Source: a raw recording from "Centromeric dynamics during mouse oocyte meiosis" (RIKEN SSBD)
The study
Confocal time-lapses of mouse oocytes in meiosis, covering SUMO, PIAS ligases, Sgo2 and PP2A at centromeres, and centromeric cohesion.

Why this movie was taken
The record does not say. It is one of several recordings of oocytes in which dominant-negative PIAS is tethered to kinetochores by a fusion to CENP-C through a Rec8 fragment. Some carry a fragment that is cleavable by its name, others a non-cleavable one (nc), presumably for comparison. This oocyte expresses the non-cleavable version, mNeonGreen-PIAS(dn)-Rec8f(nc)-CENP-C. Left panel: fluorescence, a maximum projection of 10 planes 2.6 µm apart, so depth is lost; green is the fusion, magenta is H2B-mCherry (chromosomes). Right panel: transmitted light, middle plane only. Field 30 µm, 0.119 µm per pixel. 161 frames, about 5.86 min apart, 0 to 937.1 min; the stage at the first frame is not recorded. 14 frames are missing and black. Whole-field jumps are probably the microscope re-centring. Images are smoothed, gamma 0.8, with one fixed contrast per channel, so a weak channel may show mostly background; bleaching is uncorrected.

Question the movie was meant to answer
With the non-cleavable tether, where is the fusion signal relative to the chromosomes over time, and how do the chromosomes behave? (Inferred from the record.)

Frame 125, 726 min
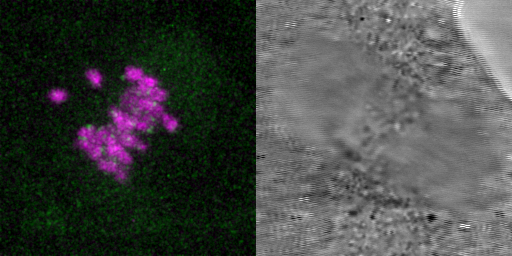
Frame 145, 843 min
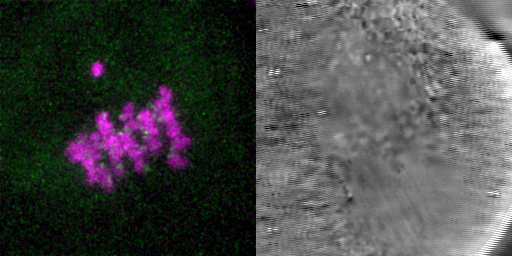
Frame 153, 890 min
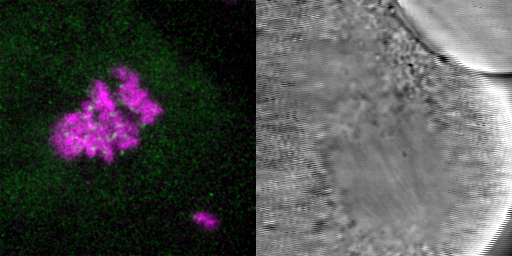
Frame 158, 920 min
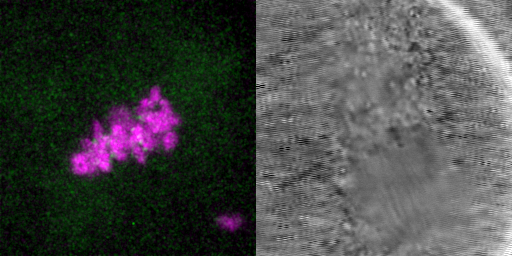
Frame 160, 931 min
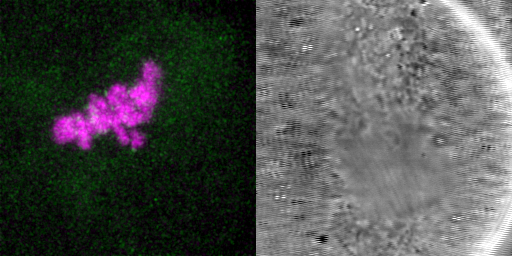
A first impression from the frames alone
A few chromosome bodies shuttle between the metaphase II plate and the poles for over 5 h without settling. Seen: from about 621 min to the end, one to three small chromatin bodies repeatedly leave the main group and return. The measured outward runs go from 9 to 16 µm (750-761 min) and from 8 to 17 µm (867-890 min), starting at 0.6-0.7 µm/min. One apparent return is about 1 µm/min (925 min). The rest of the group holds together and no anaphase II follows. Established: dyads with cohesed sister centromeres normally biorient and stay on the plate while the oocyte waits for fertilization. Inference: the bodies are single chromatids released by weakened centromeric cohesion, or dyads that keep losing one attachment. If centromeric SUMO ligation supports Sgo2-PP2A protection of Rec8, a persistent dominant-negative PIAS could produce the first. Across six oocytes the non-cleavable ones show such bodies more consistently, but one cleavable oocyte does so as well.

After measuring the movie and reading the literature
Stray chromatin bodies wander the egg's meiosis II spindle
In one mouse egg one to three small chromatin bodies, possibly single chromatids that lost their partner, keep moving between the metaphase II plate and the poles over about five hours, a behaviour already described for single chromatids in mouse eggs.

What cannot be settled comes first. These pixels do not show whether the wandering bodies are single chromatids or whole dyads, nor that the tethered PIAS fragment causes them. Counting kinetochores failed because green is near noise, and no PIAS-free tether exists in the dataset.

What is seen, in one egg: after meiosis I, when the twenty dyads should sit on the plate until fertilization, one to three small chromatin bodies lie off it from about 621 min to the end, on either side, and come and go. About eight episodes pass 10 µm. The first reader's runs are reproduced: 8.5 to 16.2 µm at 750-761 min, 7.7 to 16.6 µm over frames 149-153, and a return of 15.9 to 9.9 µm in one interval. The plate axis is steady in two of these runs, so rotation does not explain them. No single body is followed for hours, and 'returns' in a projection may be bodies passing over the plate.

What the bodies are is inferred. To frame 121 detached pieces have two sizes, median H2B 69 and 137, and a rod at frames 102-103 gives way to two small bodies. That suits chromatids. Against it, later bodies are intermediate, the last one covers nearly the area of an early rod, H2B of one likely body halves between frames, and mouse chromosomes vary threefold. I put chromatids at 60%, poorly attached dyads at 28%.

Ordinary prometaphase also sends chromosomes 15 µm out, but ends in about 70 min; here bodies remain 300-470 min after anaphase I.

The tether: detached bodies occur in 3 of 3 other testable eggs, two of them cleavable, so they are not specific to the non-cleavable version. They are still frequent at the end in 2 of 2 testable non-cleavable eggs, this one included, and 0 of 2 cleavable. In two time bins a cleavable egg scores higher than this one, and the other cleavable movie ends early. Two opened movies could not be scored. This is a lead, not a difference.

The likely source, Ding et al. 2018, could not be opened; it is cited for PIAS and SUMO keeping pericentromeric cohesin after anaphase I. The nearest paper opened shows the motion itself: in Sycp3-null eggs single chromatids at metaphase II 'either oscillated between the poles or remained stable within the metaphase plate'. What is left as new is a longer recording of such movement in one egg with another perturbation. The observation stands; its cause is untested, and it scores low.

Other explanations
1. Intact dyads repeatedly losing an attachment, for instance through altered Aurora B/C or the CENP-C fusion: about 28%. For: haspin inhibition misaligns whole chromosomes at metaphase II; area and H2B of the last body. Against: the early half-size class. Untested by kinetochore count. A mixture with chromatids is possible.
2. Slow but otherwise ordinary congression: about 7% for late events. For: in normal eggs some chromosomes move up to 15 µm from the centre; both cleavable eggs show detached bodies and mostly settle. Against: normal congression takes 70 ± 20 min; here bodies persist 300-470 min after anaphase I.
3. Cohesion fatigue, phototoxicity or culture as sole cause: about 5%. For: extended arrest scatters chromatids in human cells; light dose untested, no unexposed control. Against: bodies are off the plate by about 2.6 h after anaphase I.
4. Rotation, drift, projection or polar-body chromatin as the whole effect: under 3%. The polar body is a separate mass at the upper-right edge; motion is relative to the plate in the same frame.
Projection, smoothing and sampling: a maximum projection can hide a body above or below the plate, so a 'return' or an empty frame may be a body overlapping in depth; it shortens tilted paths and distorts H2B. It cannot create a body 16 µm from the plate. Smoothing could merge nearby bodies. Frames 5.9 min apart with gaps can swap identities, so one 'shuttle' may be several bodies.

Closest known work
Nearest, PMC11442388 (opened): live oocytes of Sycp3 knockout mice, CENP-C-EGFP and H2B-mCherry; at metaphase II single chromatids 'either oscillated between the poles or remained stable within the metaphase plate' (15 chromatids plotted). Same: behaviour, stage, chromatin label. Differs: Sycp3 loss instead of PIAS(dn), centromeres tracked in 3D, arrest followed 1.5-2 h. Left as new: only that bodies are still off the plate about 5 h on, in one egg with this tether.
PMC6680117 (opened): normal eggs; prometaphase II excursions to 15 µm, congression in 70 ± 20 min, then stable attachment.
PMC12436617 (opened): cites Ding 2018; single sisters at metaphase II after uncontrolled separase.
PMC5612927 (opened): single sisters at metaphase II after Mps1 inhibition, by spreads.
PMC3149067 (opened): scattering with partial cohesion loss in arrested human cells.
PMC8629431, PMC8013787 (opened): cohesin protection and removal in oocytes; the passages read do not describe such excursions.
Ding 2018: not in the collection, not opened.

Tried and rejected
- Comparison by time after anaphase I, fraction of frames with a small body over 2 µm away. 120-180 min: this egg 0.22, L14 0.36, L50 0.50, L22 0.22. 180-240: 0.67, 0.36, 0.30, 0.55. 240-300: 0.67, 0.70, 1.00, 0.18. 300-360: 1.00, 0.62, 0.50, 0.00 (L22: 3 frames). 360-480: 0.78, 0.67 (6 frames), 0.30, none. In two of five bins the cleavable L50 exceeds this egg, which goes against a tether effect. Farthest gap is larger here (11.1 µm) than in L50 (8.0) and L22 (5.4).
- Total to body H2B as an absolute dyad test: biased by overlap and chromosome size; used only as a relative measure.
- Kinetochore foci: too weak.
- L11 late frames as egg data: rejected, the field jumps between two cells.
- Duplicate frames: only adjacent black frames (127-128).
- Not run: linking bodies into tracks with uncertainty, and size classes in L14 and L50 on the same thresholds. Pooled size ranges in a check overlap between this egg and the others.

